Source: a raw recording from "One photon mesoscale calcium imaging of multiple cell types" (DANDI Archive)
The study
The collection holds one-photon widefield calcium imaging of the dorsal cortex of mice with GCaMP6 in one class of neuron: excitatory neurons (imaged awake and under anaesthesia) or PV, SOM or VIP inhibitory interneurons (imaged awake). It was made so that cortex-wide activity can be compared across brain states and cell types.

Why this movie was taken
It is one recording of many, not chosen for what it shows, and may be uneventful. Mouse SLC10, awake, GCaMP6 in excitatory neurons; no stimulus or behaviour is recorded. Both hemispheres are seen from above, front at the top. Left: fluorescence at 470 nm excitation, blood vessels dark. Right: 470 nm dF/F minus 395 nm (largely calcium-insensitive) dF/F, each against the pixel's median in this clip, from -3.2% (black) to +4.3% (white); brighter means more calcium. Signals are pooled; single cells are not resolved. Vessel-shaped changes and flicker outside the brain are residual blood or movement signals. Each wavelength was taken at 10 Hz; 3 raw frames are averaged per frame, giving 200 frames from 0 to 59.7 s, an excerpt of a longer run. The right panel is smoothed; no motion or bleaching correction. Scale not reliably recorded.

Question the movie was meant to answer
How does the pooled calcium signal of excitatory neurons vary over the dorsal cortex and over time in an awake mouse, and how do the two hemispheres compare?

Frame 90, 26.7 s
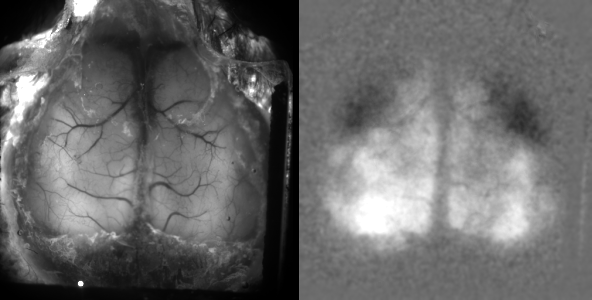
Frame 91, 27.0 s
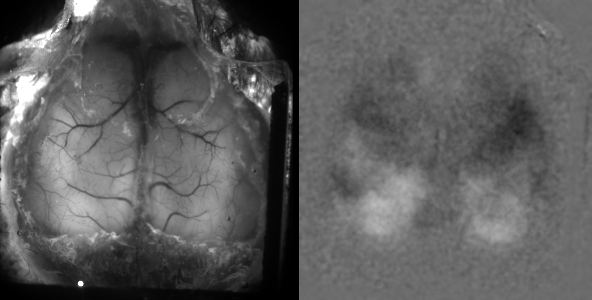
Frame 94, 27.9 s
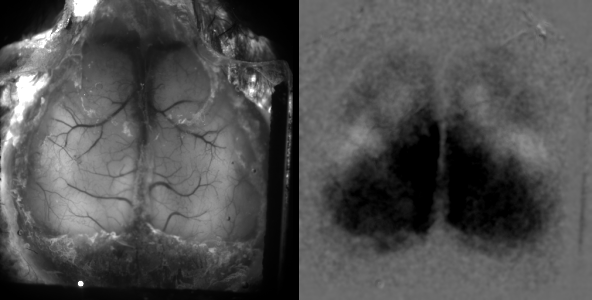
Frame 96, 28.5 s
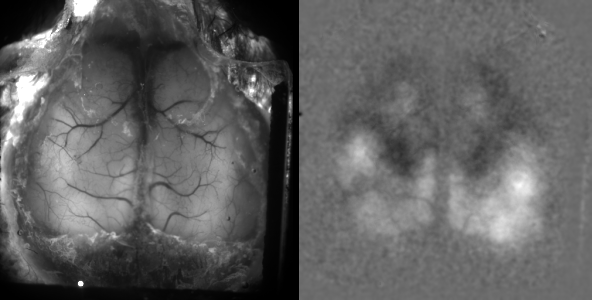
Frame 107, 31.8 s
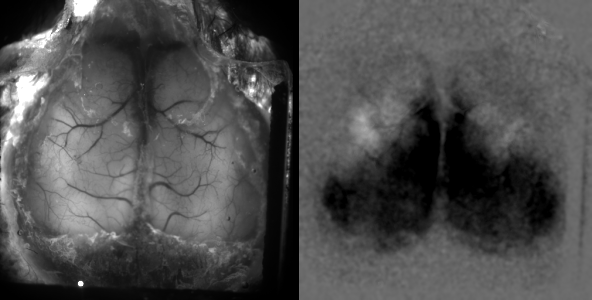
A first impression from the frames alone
The deep lows after the bursts are centred elsewhere than the bursts. The 26.7 s burst peaks in visual cortex, most on the left, and the 30.6 s burst in medial posterior and lateral visual cortex. The lows at 27.9 s and 31.8 s instead share an arrowhead shape, darkest along medial central and anterior retrosplenial cortex, with anterolateral cortex spared or raised. If local adaptation or local vessel dilation alone made the low, its depth should roughly follow burst strength. A repeated but displaced shape could instead mean a separate suppressive network state, a medial vascular territory or spatially uneven correction. The display floor clips the deepest values, so this needs the raw numbers.

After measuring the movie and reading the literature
Cortex lows after bursts are not clearly separate
In one awake mouse, two dips in cortical activity were deepest near the midline although the burst before the first was strongest in visual cortex, but the dips still partly mirror the bursts, the same dip shape appears without a burst, and blood signal probably adds to it, so a separate suppressive process is not shown.

The tests this claim most needs could not be run: measured 395 nm in the clipped medial pixels, the full recording, electrodes and behaviour. What follows rests on two lows in one awake mouse.

The reader saw two bursts of posterior activity (26.7 and 30.6 s), each followed about 1.2 s later by an arrowhead-shaped low darkest along medial cortex, and proposed that the lows come from something other than the bursts.

The lows are real. They appear in unclipped 470 nm, so neither subtraction nor the display floor made them. Rebuilt depths are about -4.0% and -3.8% medially and -3.0% and -2.6% in visual cortex; without rebuilding, medial cortex is at or below the -3.2% floor. The first burst was strongest in visual cortex. The second was already stronger medially, so by regional means displacement holds for one of two.

The lows are not independent of the bursts: maps are anticorrelated in both pairs (-0.69, -0.76). This is weak evidence for a link. Two spatial modes carry 74% of the variance, and after repair of clipping at both ends only one of two transient correlations (-0.68, -0.76) passes the 5th percentile of unrelated pairs (-0.71). Mirroring holds in 3 of 5 peak-trough pairs here and 9 of 25 in four other movies. In 470 nm alone the second pair is weak (-0.33).

Nor is the shape tied to bursts. The arrowhead recurs elsewhere in the clip, and 5 of 11 troughs follow no detected peak. In the first low, the sudden drop is similar in medial and visual cortex; the centre shifts because of a slower medial offset, present for most of the preceding 1.5 s. In the second, the offset appeared only after the burst. Offsets of this size occur in 46 of 200 frames.

Blood probably contributes. The 395 nm map correlates 0.82 and 0.84 with the lows, above the mismatched 95th percentile of 0.72, and stronger correction halves the second offset but barely alters the first. Blood alone cannot give the sharp first trough: in pixels not clipped the difference falls 1.73% while 395 nm falls 0.17%. Those exclude much of medial cortex.

Processing matters. Averaging three raw frames blurs the trough, the clip median sets what counts as low, and a one-to-one subtraction can leave uneven residue (PMC5003860).

My reading is ordinary fluctuation of a few cortical modes plus imperfect haemoglobin correction. Cause is inferred. The nearest opened paper, PMC5648115, reports averaged calcium and haemoglobin structure, not such pairs. The record says nothing on it, and the probable source paper was not available.

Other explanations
SEPARATE BURST-TRIGGERED SUPPRESSIVE STATE (about 10%). For: repeated bilateral shape (f94-f107 r 0.87); the second offset appears only after its burst. Against: 5 of 11 troughs have no preceding peak; the arrowhead also occurs without a burst; the first offset predates its burst.

MAINLY HAEMODYNAMIC, medial vascular territory (about 15%). For: 395 nm map match; the f107 offset nearly vanishes at extra factor 1.0. Against: the f94 trough is too sharp in unclipped pixels, and the difference turns positive at f96 while 395 is still low. Not testable in clipped medial pixels.

LOCAL ADAPTATION OR REBOUND (about 15%). For: pixel slopes of low on burst -0.65 and -0.58. Against: unrelated opposite-sign pairs already have median r about -0.15 to -0.2; the left-heavy f90 burst leaves no matching asymmetry (asymmetry-map r +0.36 where negative is predicted; second pair -0.27).

CLIPPING AS THE CAUSE: excluded for the arrowhead, which is in unclipped 470 nm; it does hide the true depth.

395 nm CALCIUM CROSSTALK: frame-to-frame slope 0.11 at lag 0, small (with 395 partly interpolated).

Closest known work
NEAREST: PMC5648115 (opened, passages). Same: spontaneous excitatory GCaMP6 over dorsal cortex, anaesthetised and awake, slow GCaMP and HbO2 structure in close agreement, delta-band anterior-posterior split. Differs: the split is under anaesthesia and reported as not observed awake; averaged connectivity, not burst-to-low pairs. Left as new: only a description of two lows in one awake mouse.

PMC5003860 (opened, passages): haemoglobin crosstalk is multiplicative and depends on wavelength and path length; simple corrections are approximate. Differs: general method.

PMC4922613 (opened, passages): large global blood-volume fluctuations in awake mouse cortex that correlate with pupil. Differs: intrinsic imaging with visual stimuli.

PMC10764905 (opened, passages): 470/395 nm protocol like this one and a retrosplenial-centred calcium network. Differs: network averages.

PMC11116703 (opened, passages): retrosplenial components are most frequent in deep anaesthesia and fewest awake. Differs: red indicator, no post-burst lows.

PMC5444901 (not opened; title and abstract opening): up and down states in quiet wakefulness. A lead for mechanism only.

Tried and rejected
Right panel alone: medial pixels clipped. Vessel-scale slope of 470 on 395 to fix the correction factor: 0.9-1.2, uninformative because 395 is derived from 470. Gaussian-detrended fast components (r -0.76 and -0.92): replaced, because the kernel mixes burst into low. 395 transient over all posterior pixels: replaced by never-clipped pixels. First transient correlations of -0.75 and -0.88 used smoothed maps unclipped only at the bottom; with both ends repaired and slightly different neighbour frames, posterior values are -0.63 and -0.80. Burst plus pre-burst map: R2 0.33-0.49 posterior for adjacent pairs, below 395 alone at 0.54-0.58. A check and the last movie in a check failed on script errors and were rerun.

Could not be run: the full unclipped run, measured 395 nm in clipped pixels, arterial territories, electrodes, behaviour.

